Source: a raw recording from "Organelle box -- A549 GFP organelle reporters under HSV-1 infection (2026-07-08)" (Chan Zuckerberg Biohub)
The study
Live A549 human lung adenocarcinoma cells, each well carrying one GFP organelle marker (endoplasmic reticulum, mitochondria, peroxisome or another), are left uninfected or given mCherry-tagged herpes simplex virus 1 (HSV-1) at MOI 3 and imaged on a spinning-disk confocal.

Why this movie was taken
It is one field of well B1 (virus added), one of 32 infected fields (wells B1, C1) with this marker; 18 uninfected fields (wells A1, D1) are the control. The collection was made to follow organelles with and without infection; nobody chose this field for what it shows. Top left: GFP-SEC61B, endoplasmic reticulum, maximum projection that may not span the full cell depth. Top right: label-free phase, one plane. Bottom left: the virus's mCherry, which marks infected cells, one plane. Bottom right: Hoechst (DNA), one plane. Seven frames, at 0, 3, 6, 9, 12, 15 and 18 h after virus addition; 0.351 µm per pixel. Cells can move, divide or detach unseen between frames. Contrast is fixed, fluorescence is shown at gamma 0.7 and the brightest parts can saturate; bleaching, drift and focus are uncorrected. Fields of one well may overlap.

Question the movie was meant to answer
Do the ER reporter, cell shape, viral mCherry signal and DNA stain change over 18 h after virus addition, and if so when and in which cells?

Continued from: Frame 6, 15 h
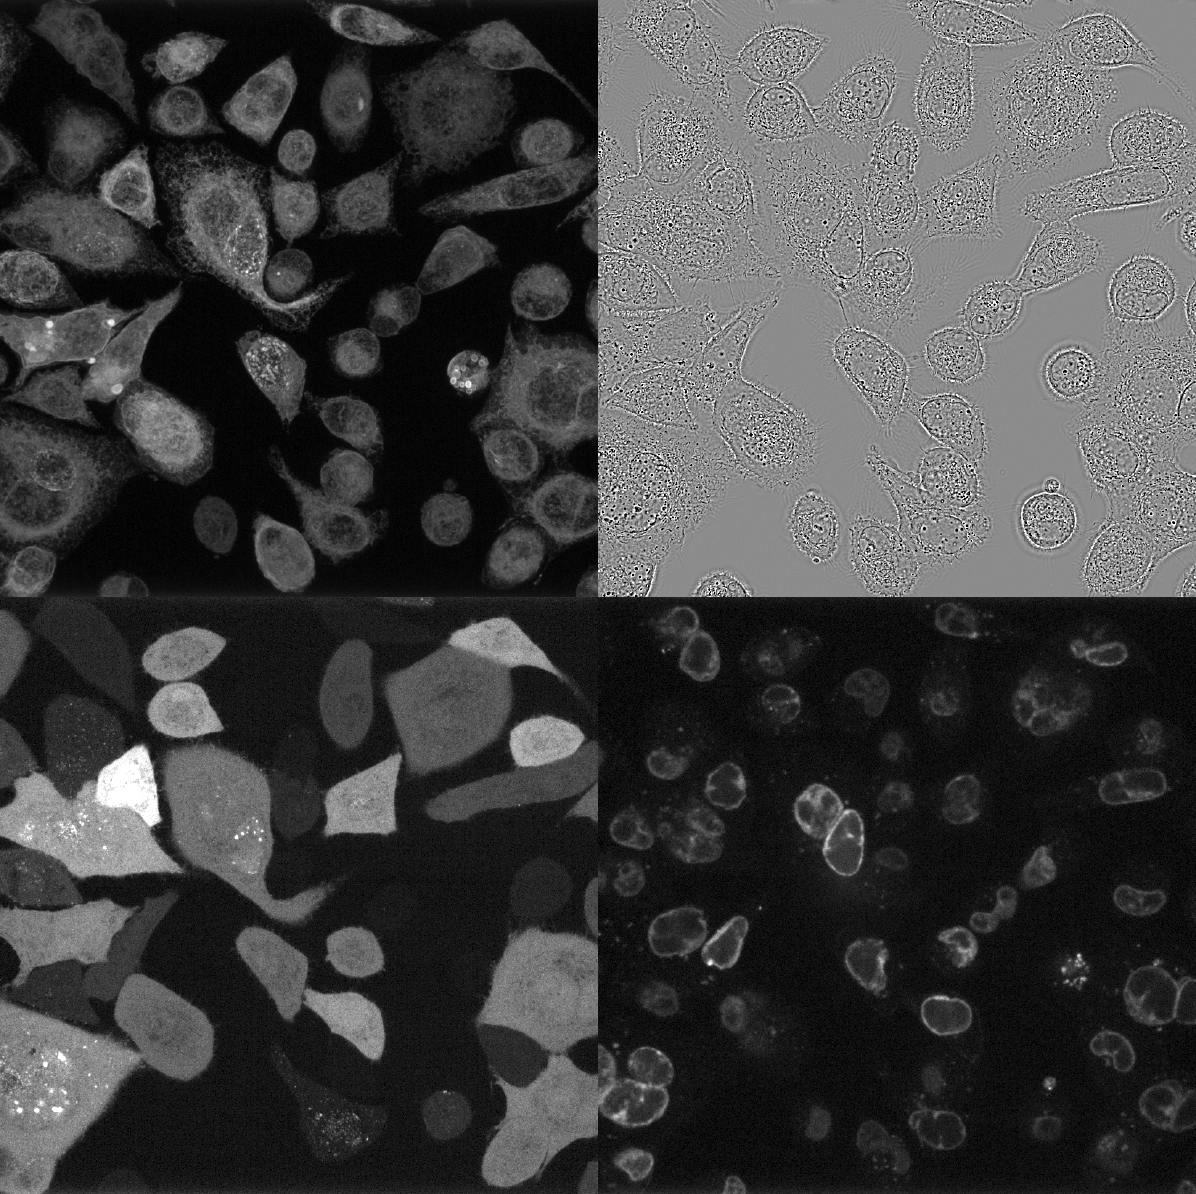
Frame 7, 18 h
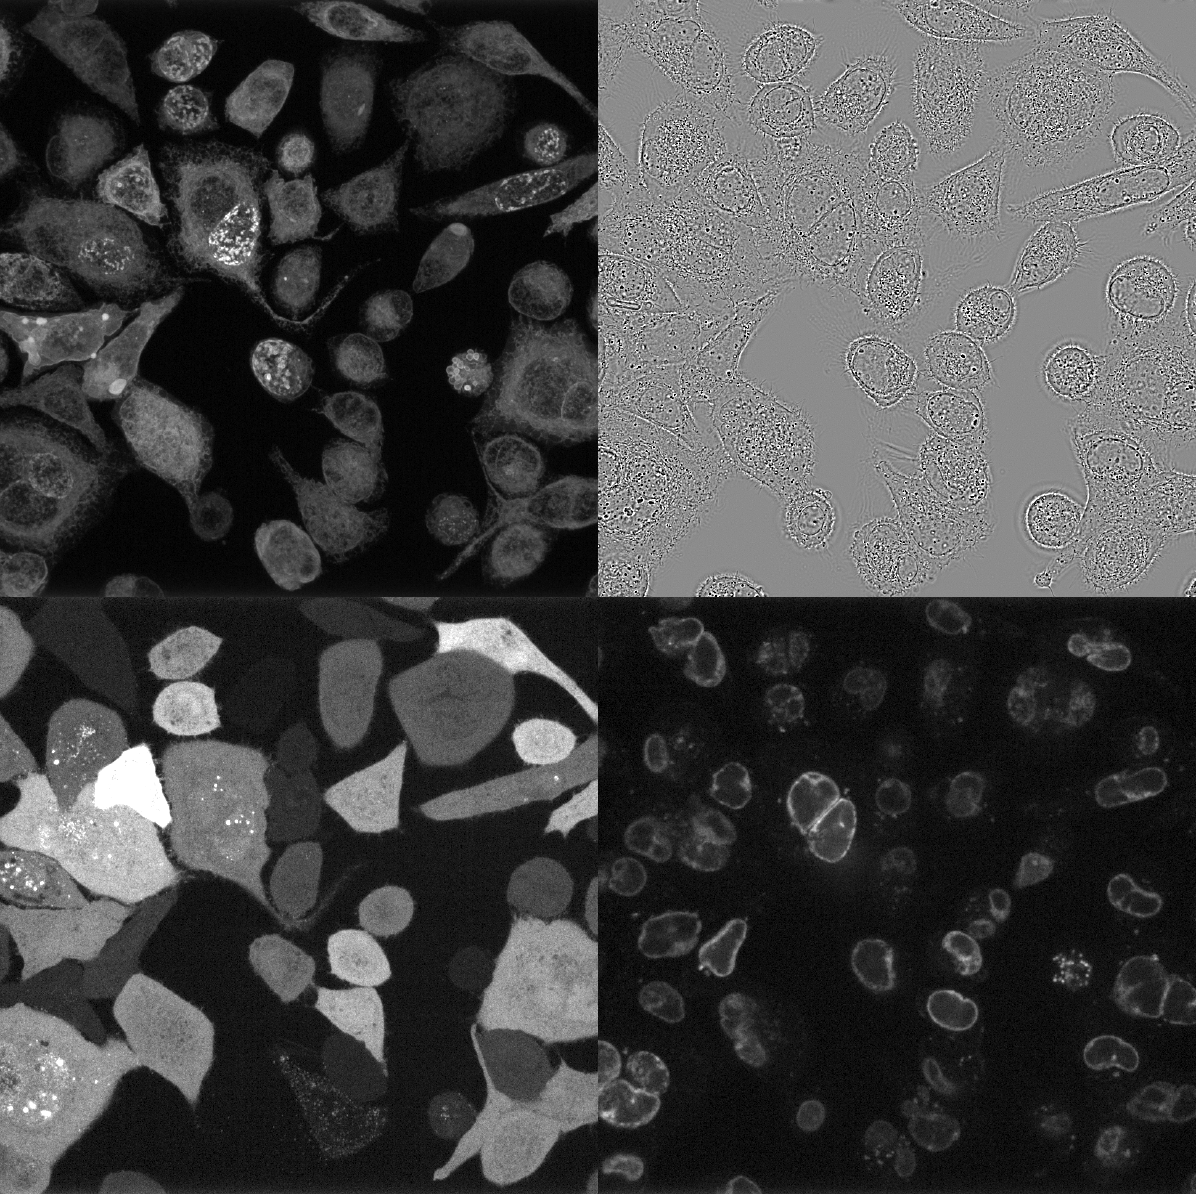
Late infection is now reorganising ER membrane at the nucleus. SEC61B granules, limited to a few cells at 15 h, have brightened sharply over one of the two central nuclei and in the broad left cell, and now appear in the upper pair, the elongated right-hand cell and its small neighbour. Peripheral ER is still lacy in several of these cells, which weakens my suggestion of general ER fragmentation and favours local folding or proliferation of nuclear envelope; in other HSV-1 work nuclear membranes expand, most strikingly into folds when the viral kinase Us3 is missing (PMC6584977). No comparable granular nuclei appear in the uninfected fields. The projection cannot show whether the granules lie in, above or below the nuclei.

The granules do not simply track mCherry level: the saturated cell has only a few, and the two central nuclei sit in equal mCherry, yet only one is heavily studded, the one whose DNA was rimmed first. Nor do they track mCherry puncta, which are absent from the upper pair.

Late onset continues: a round cell right of centre has risen from near background to moderate mCherry. The lower-centre cell keeps puncta with very little bulk signal, so puncta alone don't predict later accumulation. DNA rims persist, and the cell below the central pair has rounded, but most infected cells remain attached.

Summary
HSV-1 uses the host nucleus to replicate DNA and the ER to make its glycoproteins, so infection should remodel both. At 0–3 h the A549 cells had a reticular ER, textured chromatin and background mCherry. By 6 h many had contracted, yet only one clearly expressed mCherry, with a second barely above background; some cells later re-spread, but covered area fell from about 73% at 3 h to 51% at 12 h. Viral expression was asynchronous, reaching about thirteen cells at 9 h, about half at 12 h and most by 15 h, with a few still near background at 18 h. From 9 h, DNA in positive cells moved to the nuclear edge around dark interiors, consistent with replication compartments displacing host chromatin. mCherry puncta appeared in a few cells from 9 h, and by 15 h coarse foci lay inside some remodelled nuclei. From 15 h, SEC61B granules gathered at some nuclei and became brighter and more widespread by 18 h. This fits local folding or proliferation of nuclear-associated membrane better than ER collapse, because peripheral ER often stayed lacy. Most infected cells remained attached.

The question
All four readouts change, and comparison with uninfected fields ties most of the changes to infection. mCherry is clearest: one or two cells at 6 h, then spreading expression at 9–18 h, and none in the three uninfected fields examined. Chromatin rims are clear in several positive cells at 9 h and common by 15–18 h; uninfected nuclei stay textured. General Hoechst dimming also occurs in uninfected fields, so it is not specific. SEC61B granules at nuclei appear late, at 15–18 h, in a subset of mCherry-positive cells, recur in other infected fields and were not seen in uninfected ones. Contraction is the earliest change: covered area falls between 3 and 6 h in all three infected fields examined, while it rises throughout in the uninfected ones. In single cells it is a poor marker, because it mostly precedes detectable mCherry, is partly reversible, and many strongly positive cells stay spread. Handling differences between wells are not excluded, and mCherry-negative cells may still be infected.

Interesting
1. SEC61B granules differ sharply between the two adjoining central nuclei at 18 h although both sit in the same mCherry level. The studded nucleus had rimmed DNA by 9 h, the other only at 15 h, so nuclear membrane remodelling may follow each nucleus's own replication or egress stage. The granules are clear, their cause uncertain. Test with z-stacks, lamin and capsid labels, correlative electron microscopy and nuclear-egress mutants.

2. Those central nuclei belonged to two separate cells at 9 h, one at background and one barely positive. From 12 h they share one outline with equal mCherry and no step between them, whereas other touching cells show sharp steps. Infected cells have probably fused, though no rupture of the membranes was seen; confidence is moderate. Test with faster imaging, membrane labels, mixing of two differently labelled cell populations, and a fusion-defective gB mutant.

3. mCherry puncta and bulk signal are uncoupled: the lower-centre cell gains fine puncta between 12 and 15 h with almost no diffuse signal, yet its DNA is rimmed, while the saturated cell lacks obvious puncta, though saturation could hide them. The fine puncta could be received particles, endosomes or new assemblies, and differ from the coarse foci inside other nuclei. I am fairly sure of the former pattern only. Test with capsid and endosome co-labelling and by blocking viral DNA replication.

